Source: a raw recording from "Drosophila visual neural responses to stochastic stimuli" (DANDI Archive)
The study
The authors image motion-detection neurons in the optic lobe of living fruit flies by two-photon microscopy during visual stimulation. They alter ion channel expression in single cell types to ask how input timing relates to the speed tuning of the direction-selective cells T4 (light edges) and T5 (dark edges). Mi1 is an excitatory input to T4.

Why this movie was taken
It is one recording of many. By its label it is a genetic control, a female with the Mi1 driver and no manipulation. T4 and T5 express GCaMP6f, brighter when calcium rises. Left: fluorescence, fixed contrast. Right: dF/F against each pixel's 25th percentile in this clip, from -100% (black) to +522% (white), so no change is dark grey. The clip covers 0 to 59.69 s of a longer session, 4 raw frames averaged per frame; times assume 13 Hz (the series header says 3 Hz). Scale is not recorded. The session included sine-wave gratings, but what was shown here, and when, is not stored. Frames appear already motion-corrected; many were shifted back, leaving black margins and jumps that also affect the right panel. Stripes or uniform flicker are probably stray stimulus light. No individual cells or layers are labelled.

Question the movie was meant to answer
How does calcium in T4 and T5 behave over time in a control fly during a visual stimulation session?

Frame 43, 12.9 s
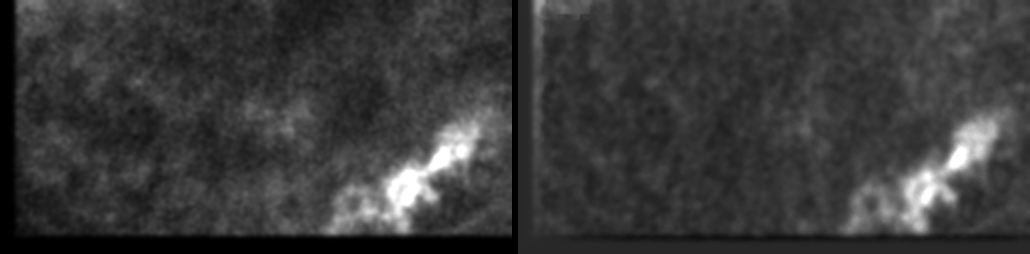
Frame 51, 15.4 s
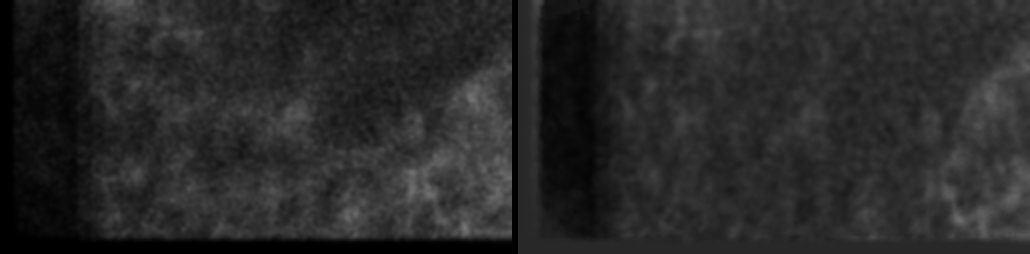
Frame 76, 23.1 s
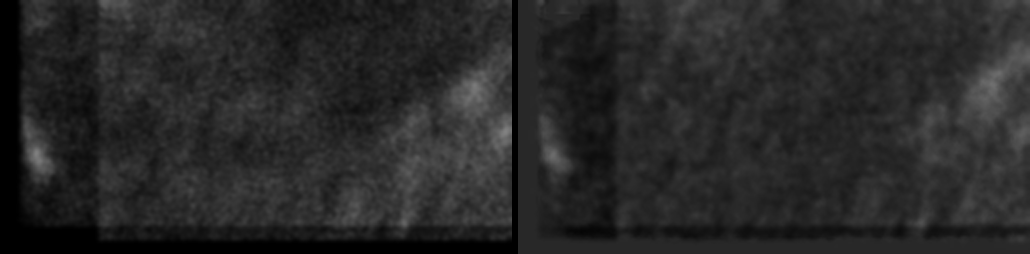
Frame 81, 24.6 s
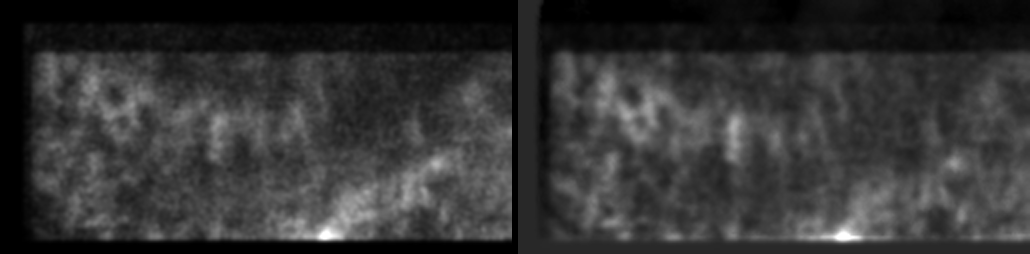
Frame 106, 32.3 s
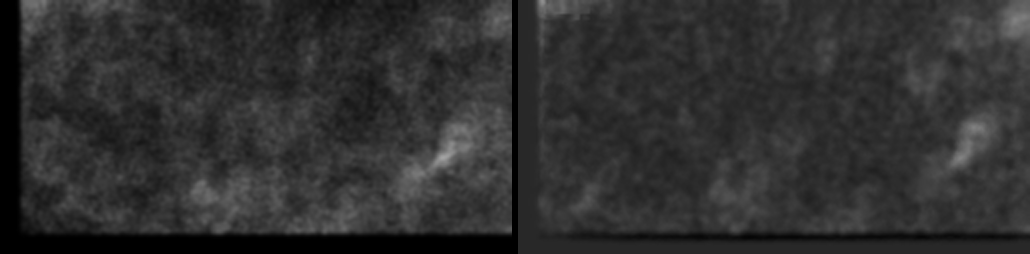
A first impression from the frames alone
A second arc, inside the wave path, is active almost all at once rather than in sequence. Frames: at 16.9 and 18.5 s a strand, the central cluster and the far strip are raised together. They lie roughly along an arc inside the outer margin used by the four waves. Much of this arc is raised again at 24.6 s, and part of it at 28.9 s. Unlike the outer margin, it shows no clear travelling peak. Established: the lobula plate has four direction-tuned layers, with each opposite-direction pair in neighbouring layers. Inference: if the outer strips are one opposite pair, the inner arc could belong to the orthogonal pair and be driven together by motion across the wave axis. The notes treat these as separate local responses and do not join them into one structure. Weakness: 16.9, 18.5 and 24.6 s all have vertical registration shifts, so a deeper plane may be exposed.

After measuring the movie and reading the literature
Inner strand joins waves, plus one shared glow
A strand of motion-sensing nerve endings in one fly's visual system glows along its length for about three seconds, starting slightly earlier at one end, but at other moments the same strand also takes part in the travelling waves, so it is not a separate pathway that never carries waves.

T4 and T5 cells report local image motion, and their endings form layered maps of the visual field (established). An edge crossing the screen should sweep along a strip; one moving at right angles should light a row together. The first reader proposed that an inner arc in this control fly is such a second strip, active at once and not swept.

The deciding tests, direction tuning, depth and fly movement, cannot be run: no stimulus log, second channel or behaviour record is stored.

An event is there. In frames 54-64 the beads, central cluster and far strip are raised together. It is confined to the inner arc: dF/F about 1.03 there against 0.24 in the gap and at the outer margin. It is one event in one fly. Its plateau and decay are shared, but its onset is staggered, +1.44 frames/100 px [0.46, 2.25], so 'all at once' holds only in part. A focal change is not the simple cause: texture is recovered after realignment and the strand fades from 2.05 to 0.29 with the margin nearly constant. Frame averaging blends shifted frames and could add to it.

The contrast with the outer margin fails. Onsets along the inner arc are ordered in 4 of 4 waves, with the outer margin's signs (3 of 4 by centroid). Against my reading, the tissue between the arcs carries waves 3 and 4 more strongly than the arc, so only waves 1 and 2 are locally stronger there. The reader's example at 24.6 s is wave 2. The far strip was already active and later brightens alone; outside waves it correlates with bead 1 at only 0.28 and with the cluster at 0.04.

Across 5 other movies the waves recur in 17 of 20 cases, implying a shared stimulus (inference). The event clearly recurs in 0 of 5, though firm absence was measured in only one, 15982795 (z 0.8). There a deep row does fire nearly together at frames 31, 111 and 190, a better candidate for orthogonal drive, with the central cluster here rising near two of those times.

The best reading is a swept retinotopic strip plus a local, fly-specific episode of unknown cause (about 0.45); self-motion is plausible because retinal saccades activate visual neurons, and a slow or tonic stimulus response remains open. The nearest opened paper, PMC8769539, already maps layered T4/T5 edge responses. What is left as new is one unexplained plateau. The source paper could not be opened. Interest is low.

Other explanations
1. Orthogonal-direction layer pair driven together (the reader's reading). Needed test: direction tuning per pixel; cannot be run. For: event confined to the inner arc (1.03 v 0.24); in 15982795 a deep row fires within about 1-2 frames over x 65-170 at frames 31, 111 and 190 (robust z 14.8, 13.8, 11.8), with little response to waves 1, 2 and 4 (2.7, 1.1, 1.2; the frame 111 episode overlaps wave 3). Main central cluster peaks near two of those times (32 and 193; 1.35 and 0.63). Against: the arc also answers the waves; the event's time matches none of those episodes; onset staggered; far strip decoupled. About 0.15.
2. Depth change or registration. Needed test: calcium-independent channel; absent. For: frames 54-58 and 61-67 are shifted; in-place texture r 0.13, about 0.79 after realignment. Against: strand changes within near-constant margins and is bright without margins. About 0.15 as main cause; partial contribution open.
3. Tonic or slow response to the screen left after wave 1. For: static stripes between waves in 15982669; staggered onset in the wave direction. Against: strand rises about 3 s after wave 1 ends, with nothing similar between waves 3 and 4 (0.20 v 0.17 quiet). About 0.25.
4. For the inner waves only: out-of-focus or neighbouring signal. For: gap exceeds inner arc in waves 3 and 4. Against: inner exceeds gap in waves 1 and 2. About 0.2 that all inner waves are spread.

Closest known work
Nearest, opened in passages: PMC8769539, GCaMP6f in T4/T5 terminals, ON and OFF edges in four or eight directions, layers with topographic tuning. Same: indicator, cells, layered strips. Differs: known stimulus and direction mapping. Left as new: one 3 s inner-arc plateau in one fly, cause unknown; no such event in the passages read.
PMC5582866 (opened, passages): layers 1-4 tuned front-to-back, back-to-front, up, down; same layer principle, known stimulus.
PMC5047565 (opened, passages): layer maps for cardinal and diagonal gratings; no timing along a strip in passages read.
PMC12488493 (opened, passages): T4 retinotopy from EM; no event of this kind in passages read.
PMC10103069 (opened, passages): spontaneous retinal saccades activate HS/VS cells; different cells, eye tracked; a lead only.

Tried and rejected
Fixed-coordinate ROIs: residual offsets found, so redone on realigned frames. First cross-movie kymographs saturated on black margins; redone with masking. My first 'no travel' result used centroid times over the plateau; onset timing shows a stagger, so that claim is narrowed. Simulated power for a coherent delay in the whole event was 0.9 at 1 and 1.0 at 2-3 frames/100 px, with 6% false positives (assuming independent noise), so a wave-like shift of the entire event is unlikely while a shift of the onset alone is not excluded. Gap control weakens inner waves 3 and 4. Processing: 4 raw frames are averaged, some with different shifts, so delays under about 0.3 s are unresolved and blended frames (58-60) can make shared dips and raise correlations; the single plane and 25th-percentile baseline can merge depths or change amplitudes. Averaging alone cannot make a 10-frame rise, but shifts could contribute. The 60 s excerpt contains no full-session repeat.

